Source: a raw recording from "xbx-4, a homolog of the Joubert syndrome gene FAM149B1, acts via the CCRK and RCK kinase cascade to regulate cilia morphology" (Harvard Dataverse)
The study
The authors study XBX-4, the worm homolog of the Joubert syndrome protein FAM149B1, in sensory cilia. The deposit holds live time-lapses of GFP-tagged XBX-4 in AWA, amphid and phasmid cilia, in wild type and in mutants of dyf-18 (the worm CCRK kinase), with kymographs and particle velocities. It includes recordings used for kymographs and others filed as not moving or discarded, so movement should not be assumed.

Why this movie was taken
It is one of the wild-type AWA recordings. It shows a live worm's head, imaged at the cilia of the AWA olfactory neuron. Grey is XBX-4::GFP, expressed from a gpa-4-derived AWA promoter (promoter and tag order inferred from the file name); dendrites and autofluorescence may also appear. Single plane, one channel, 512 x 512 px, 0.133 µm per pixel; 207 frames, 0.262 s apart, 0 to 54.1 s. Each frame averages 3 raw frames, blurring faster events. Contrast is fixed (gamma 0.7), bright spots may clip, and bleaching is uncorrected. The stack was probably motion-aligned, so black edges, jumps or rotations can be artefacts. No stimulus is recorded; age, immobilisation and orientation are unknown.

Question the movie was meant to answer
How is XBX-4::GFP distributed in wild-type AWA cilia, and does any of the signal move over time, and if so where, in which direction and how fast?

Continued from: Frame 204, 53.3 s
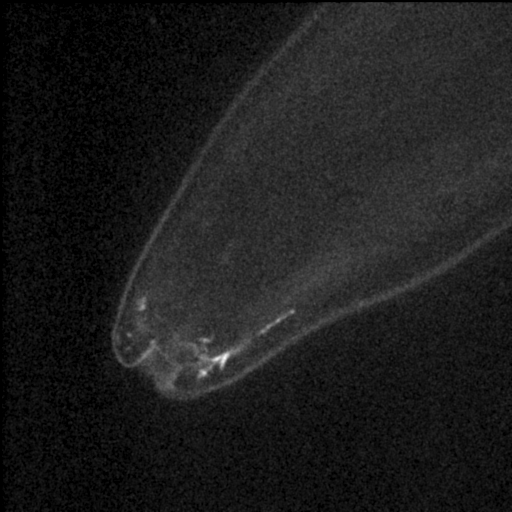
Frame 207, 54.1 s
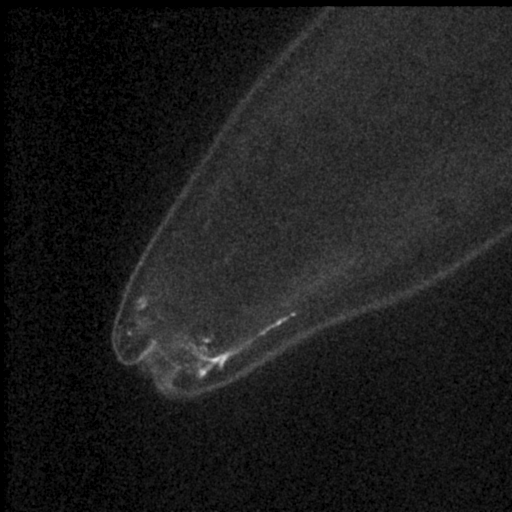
The worm's head is still bending toward the near side as the recording ends, carrying the AWA neuron's main XBX-4::GFP pools with it. Behind the fork, both body walls swing that way by a further 5 pixels or so (0.6 to 0.7 µm), and the alignment corrects a few more pixels of head shift, again mostly sideways. Continued near-side muscle contraction is probable.

The rear bead swings about two to three pixels toward the near wall, mostly across its line, while its distance from the fork stays within about a pixel. Continuous IFT would cover three to nine. A middle bead stands out again, and a thin arc now joins the fork to the curled filament; with no particle seen arriving, refocusing remains likelier than delivery.

Over 54 s, XBX-4 stays concentrated at the probable proximal cilium, with weaker signal in branches and in the beaded line. The bright beads never make a sustained run. The one movement that could be followed along the line is the faint pulse at 5.8 to 8.1 s, toward the cilium at about 2.2 µm/s; a single weak track cannot settle its nature. Other faint, brief transport and slow exchange remain unresolved.

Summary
AWA neurons build branched olfactory cilia that cannot make their own protein. Other work shows that IFT motors supply them, typically at 0.5 to 1.5 µm/s, and that in AWA this traffic is seen in the primary stalk and very rarely in thin branches [PMC11593760]. From 0.0 to 54.1 s, XBX-4::GFP stayed richest in a forked structure about 9 µm behind the nose, probably the proximal cilium and first branches. Weaker signal lay in fine branches, in a beaded line behind the fork, and in the presumed other AWA. These pools persisted and travelled with the tissue, while the beaded line dimmed by roughly a fifth, probably through bleaching or focus. The head swung slightly to the near side at 10 to 14 s, turned and drew back at 18 to 21 s, partly recovered by 26.3 s, bent toward the far side and drew back again at 39 to 42 s, returned by 46.7 s, and bent toward the near side from about 51.7 s to the end. Head muscle probably drove this. The beads blurred into a streak and resolved again (30.2 to 37.6 s), and the curled branch repeatedly broke up and re-formed, often as other structures changed focus, so refocusing is likelier than XBX-4 delivery or loss.

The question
The movie answers this partly. Distribution is the clearer part: XBX-4::GFP concentrates at the probable proximal cilium and extends into branches, with a weaker beaded pool behind (0.0, 32.6 and 54.1 s). Without a base marker, these identities remain provisional. As for movement, no bright bead made a sustained run: the line stayed 4.6 to 5.3 µm long and its rear end 10.5 to 11.6 µm behind the fork throughout, whereas continuous IFT would have covered far more. Most bright XBX-4 therefore looks anchored or paused. One faint pulse probably moved: from about 5.8 to 8.1 s it ran some 5 µm from the rear bead to the front bead, toward the cilium, at about 2.2 µm/s. It followed the line and stood out from frame-shuffled controls, but it is a single weak track. No clear retrograde run was found, and no track was found in the fork or stem, where the bright static signal would hide faint trains.

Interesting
1. The pulse at 5.8 to 8.1 s is faster than typical IFT and lies behind the probable cilium. It could be XBX-4 on a vesicle or cluster carried along the dendrite toward the ciliary base, or a sweep of focus along the line. Confidence is moderate that something advanced, low about what. Faster imaging, with a vesicle marker and in dynein or kinesin mutants, would test this.

2. The beaded line occupies only about 5 µm, begins roughly 6 µm behind the fork, and often ends in a compact bead. It could be distal dendrite with stationary vesicles or a scaffold. It could also be a process running back from the ciliary base: another wild-type recording of this set shows beaded processes beside a dimmer dendrite. Confidence is high that it persists, low about its identity. Z-stacks with dendrite-fill and transition-zone markers would tell.

3. The line stretched whenever the head drew back. Its rear end moved about 0.5 to 0.7 µm away from the fork at 18 to 19 s and again at 38 to 41 s, and it shortened as the head returned. The dendrite may stretch and recoil elastically. Confidence is moderate, because two episodes agree but tilt could mimic this. Fast volumetric imaging of a dendrite fill, with and without paralysis, would help.

